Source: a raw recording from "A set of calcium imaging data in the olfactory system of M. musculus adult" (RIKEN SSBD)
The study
The authors use in vivo two-photon GCaMP imaging in the adult mouse olfactory system, from sensory neurons to mitral/tufted (M/T) cells, to compare activity during nasal airflow (natural breathing, artificial sniffing or continuous flow) and during odors at several dilutions.

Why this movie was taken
It is one of a series of short scans of the dorsal olfactory bulb in an anesthetized mouse, recording ongoing activity in M/T cell dendrites in glomeruli. The indicator is GCaMP3 (brighter when calcium rises); the mouse line is not given. No odor is listed; sniff times and airflow condition are unknown. Both panels show the same 509 x 509 µm field, 1.99 µm per pixel. Left: fluorescence in gray, lightly smoothed. Right: dF/F with a 5 µm blur; black no change, red +12%, yellow +32%, white +60% or more, blue -10%, cyan -20%. There are only 3 frames, 0.429 s apart (0.0 to 0.9 s). The baseline is the mean of the whole movie, not a rest period, so red and blue are relative to that mean. There is no motion or bleaching correction. The scan cannot resolve sniffs, and fast flicker or banding may be aliasing.

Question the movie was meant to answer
Without a listed odor, does fluorescence in the M/T dendrites change between frames, and if so, where and is it local or field-wide?

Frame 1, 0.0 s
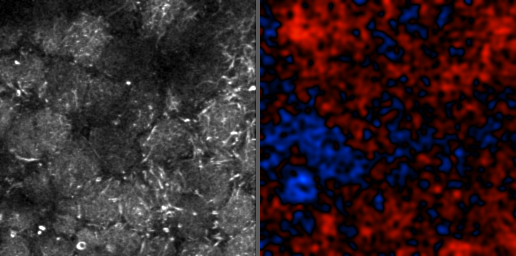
Mitral and tufted (M/T) cells send their apical dendrites up into the surface of the olfactory bulb, where each tuft branches inside a glomerulus. These tufts appear here as rounded, finely textured patches tens of micrometres across, separated by darker gaps, with brighter dendrite-like strands running between some of them. Sensory axons expressing one odorant receptor converge on each glomerulus and release glutamate onto its tufts, while local interneurons restrain both sides of the synapse. GCaMP3 reports the resulting calcium entry. Other work shows that nasal air movement alone can pace this circuit, at least partly because sensory neurons sense mechanical pressure as well as odor [PMC7378796, PMC8007577], so the experiment asks what the dendrites do with no odor listed.

Calcium is already uneven between glomeruli, in both directions. A compact patch of dim neuropil, the size of a small glomerulus, averages about 6% below its own movie mean and reaches about 10% below at its lowest. The neighbouring cluster of glomeruli is less low, at about 2-4% below. The high sites are at least as marked: a dim glomerular region farther away averages about 10% above its mean, a glomerulus at the edge of the field about 8%, and much of the remaining field is weakly high. Because these patches are the size of glomeruli, tufts sharing input probably vary together, whereas the fine mottling is probably noise. The mean includes this frame, so low or high is only relative to the other frames and does not show that tufts are inhibited or excited now.

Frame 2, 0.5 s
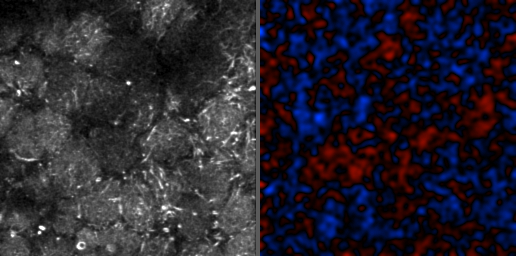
Calcium in the M/T tufts moves in opposite directions at different sites, and the largest change is a loss. The distant dim region that began about 10% above its movie mean drops to about its mean within one frame interval, the edge glomerulus falls by about 8 points, and most of the field slips more weakly, by about 2 points on average. Against this decline, part of the earlier low cluster recovers: one glomerulus goes from about 2% below its mean to 2% above, together with the adjoining edge of a dim glomerulus beside it, and the compact low patch climbs from 6% below to about 1% below. An adjoining glomerulus recovers only in the half nearer to them; its other half stays about 4% low, so neighbours, and even parts of one glomerulus, do not recover together. On the other side of the field, another glomerular patch rises weakly.

The tufts keep their place, and the brightest dendrites and cell bodies change by only about 1%, so displacement, bleaching or defocus shared by the whole field does not explain the local losses. Local recovery would fit renewed sensory input or relief from interneuron inhibition, and the losses would fit calcium clearance after earlier activity or inhibition, but the movie cannot separate these. Breathing may pace such changes: in faster scans of this series, some sites brighten and dim about 2.7 times a second. A cycle that short fits inside one frame interval here, so a rise or fall between frames need not be a single slow event. The finer mottling remains noise-like.

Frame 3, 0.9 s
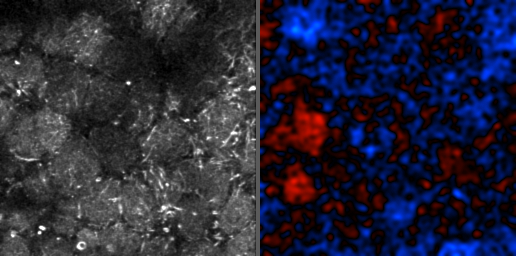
M/T tufts in one glomerulus now load with calcium. The glomerulus that stayed partly low at 0.5 s climbs from about 2% below its movie mean to about 6% above it, peaking near 11%, and brightens visibly in the raw fluorescence. The rise is strongest in the half that had stayed low and fades near the border; an abutting lobe rises less, by about 3 points. This is expected if tufts sharing one receptor's sensory input are driven together, with the second lobe receiving less or other input. The separate compact dim patch also rises, from about its mean to about 7% above it. The glomerulus beside both, which recovered first, slips back to its mean, and the dim glomerulus next to that falls about 2% below. Neighbours therefore differ in timing.

Elsewhere calcium drops just as strongly at discrete sites. The distant dim region and the edge glomerulus each fall to about 9% below their means, a small bright glomerulus falls to about 5% below, and the patch that rose weakly at 0.5 s reverses. The field as a whole loses less than 1 point, and the brightest dendrites and cell bodies only about 1%, so uniform bleaching or defocus cannot account for these local losses. Glutamate release driven by airflow or spontaneous activity probably underlies the rises; calcium clearance or inhibition could explain the falls. Fluorescence thus changes locally in both directions with no odor listed, but three frames cannot show a rhythm or identify airflow as the cause.

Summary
Each glomerulus gathers sensory axons that carry one odorant receptor. Their glutamate depolarizes the apical tufts of mitral and tufted (M/T) cells, interneurons restrain both sides, and GCaMP3 reports tuft calcium. At 0.0 s, a compact dim patch averaged about 6% below its movie mean and a neighbouring cluster of glomeruli 2-4% below, while a distant dim region and a glomerulus at the edge of the field were 8-10% above theirs. At 0.5 s, one glomerulus in the cluster and the adjoining edge of a dim one rose slightly above the mean, a neighbour stayed half low, and the two high sites fell to about their means. At 0.9 s, that neighbour and the compact patch reached about 6-7% above the mean (10-11% at their peaks), the first riser slipped back, and the two falling sites reached about 9% below. Sensory input, driven by airflow or spontaneous, probably caused the local rises; calcium clearance or inhibition could explain the local falls. The tufts did not shift measurably, and the brightest dendrites and cell bodies changed by only about 1% per interval, so gross movement, uniform bleaching or defocus cannot explain the local changes.

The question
The movie answers this partly. Fluorescence does change without a listed odor, and the clearest changes are local and go both ways: a glomerulus and a compact dim patch go from low to high, a glomerulus beside them peaks at 0.5 s, and at least two other sites go from high to low by as much or more. On top lies a weak, broad decline of about 3 points, mostly in the first interval. Faster scans of the series also start a few percent brighter than they continue, so this broad part may be settling or bleaching at scan start rather than neuronal activity. With a three-frame mean as baseline, a site that starts low must later read high, but nothing forces different sites to move in opposite directions. Rhythm, airflow dependence and resting calcium remain unanswered.

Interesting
1. The strongly rising glomerulus looks two-lobed. One lobe has a half that is still low at 0.5 s and gains about 8 points overall by 0.9 s; the other gains about 3 points in each interval. These may be two abutting glomeruli, or one with uneven tuft recruitment. Confidence is moderate for the difference and low for the cause. Faster imaging, a z-stack and labelled receptor axons would test it.

2. Adjacent glomeruli peak in different frames. Their inputs may prefer different breathing phases, or one may inhibit the other. In faster scans of the series, some sites cycle about 2.7 times a second. If these glomeruli did too, each frame here would catch them only about a sixth of a cycle later than the last, after one full unseen cycle, so a fast rhythm could look like these slow rises and falls. That the rhythm is breathing is a guess, although anesthetized rodents breathe at 2-4 Hz [PMC7378796]. Confidence is moderate for the order and low for the mechanism. Fast imaging with recorded breathing, naris occlusion and blockade of inhibition would test it.

3. A ring-shaped cell body stays bright throughout, within about 2% of its mean, although its brightest part is clipped. It is probably a superficial or external tufted cell whose indicator is excluded from the nucleus, with high expression or resting calcium. It looks about 20 µm across, inflated by blur and clipping; median somata in the glomerular layer are about 6-10 µm, the tufted types among the larger [PMC6096045]. Confidence is low. Calcium-independent co-labelling and longer recordings would distinguish these.

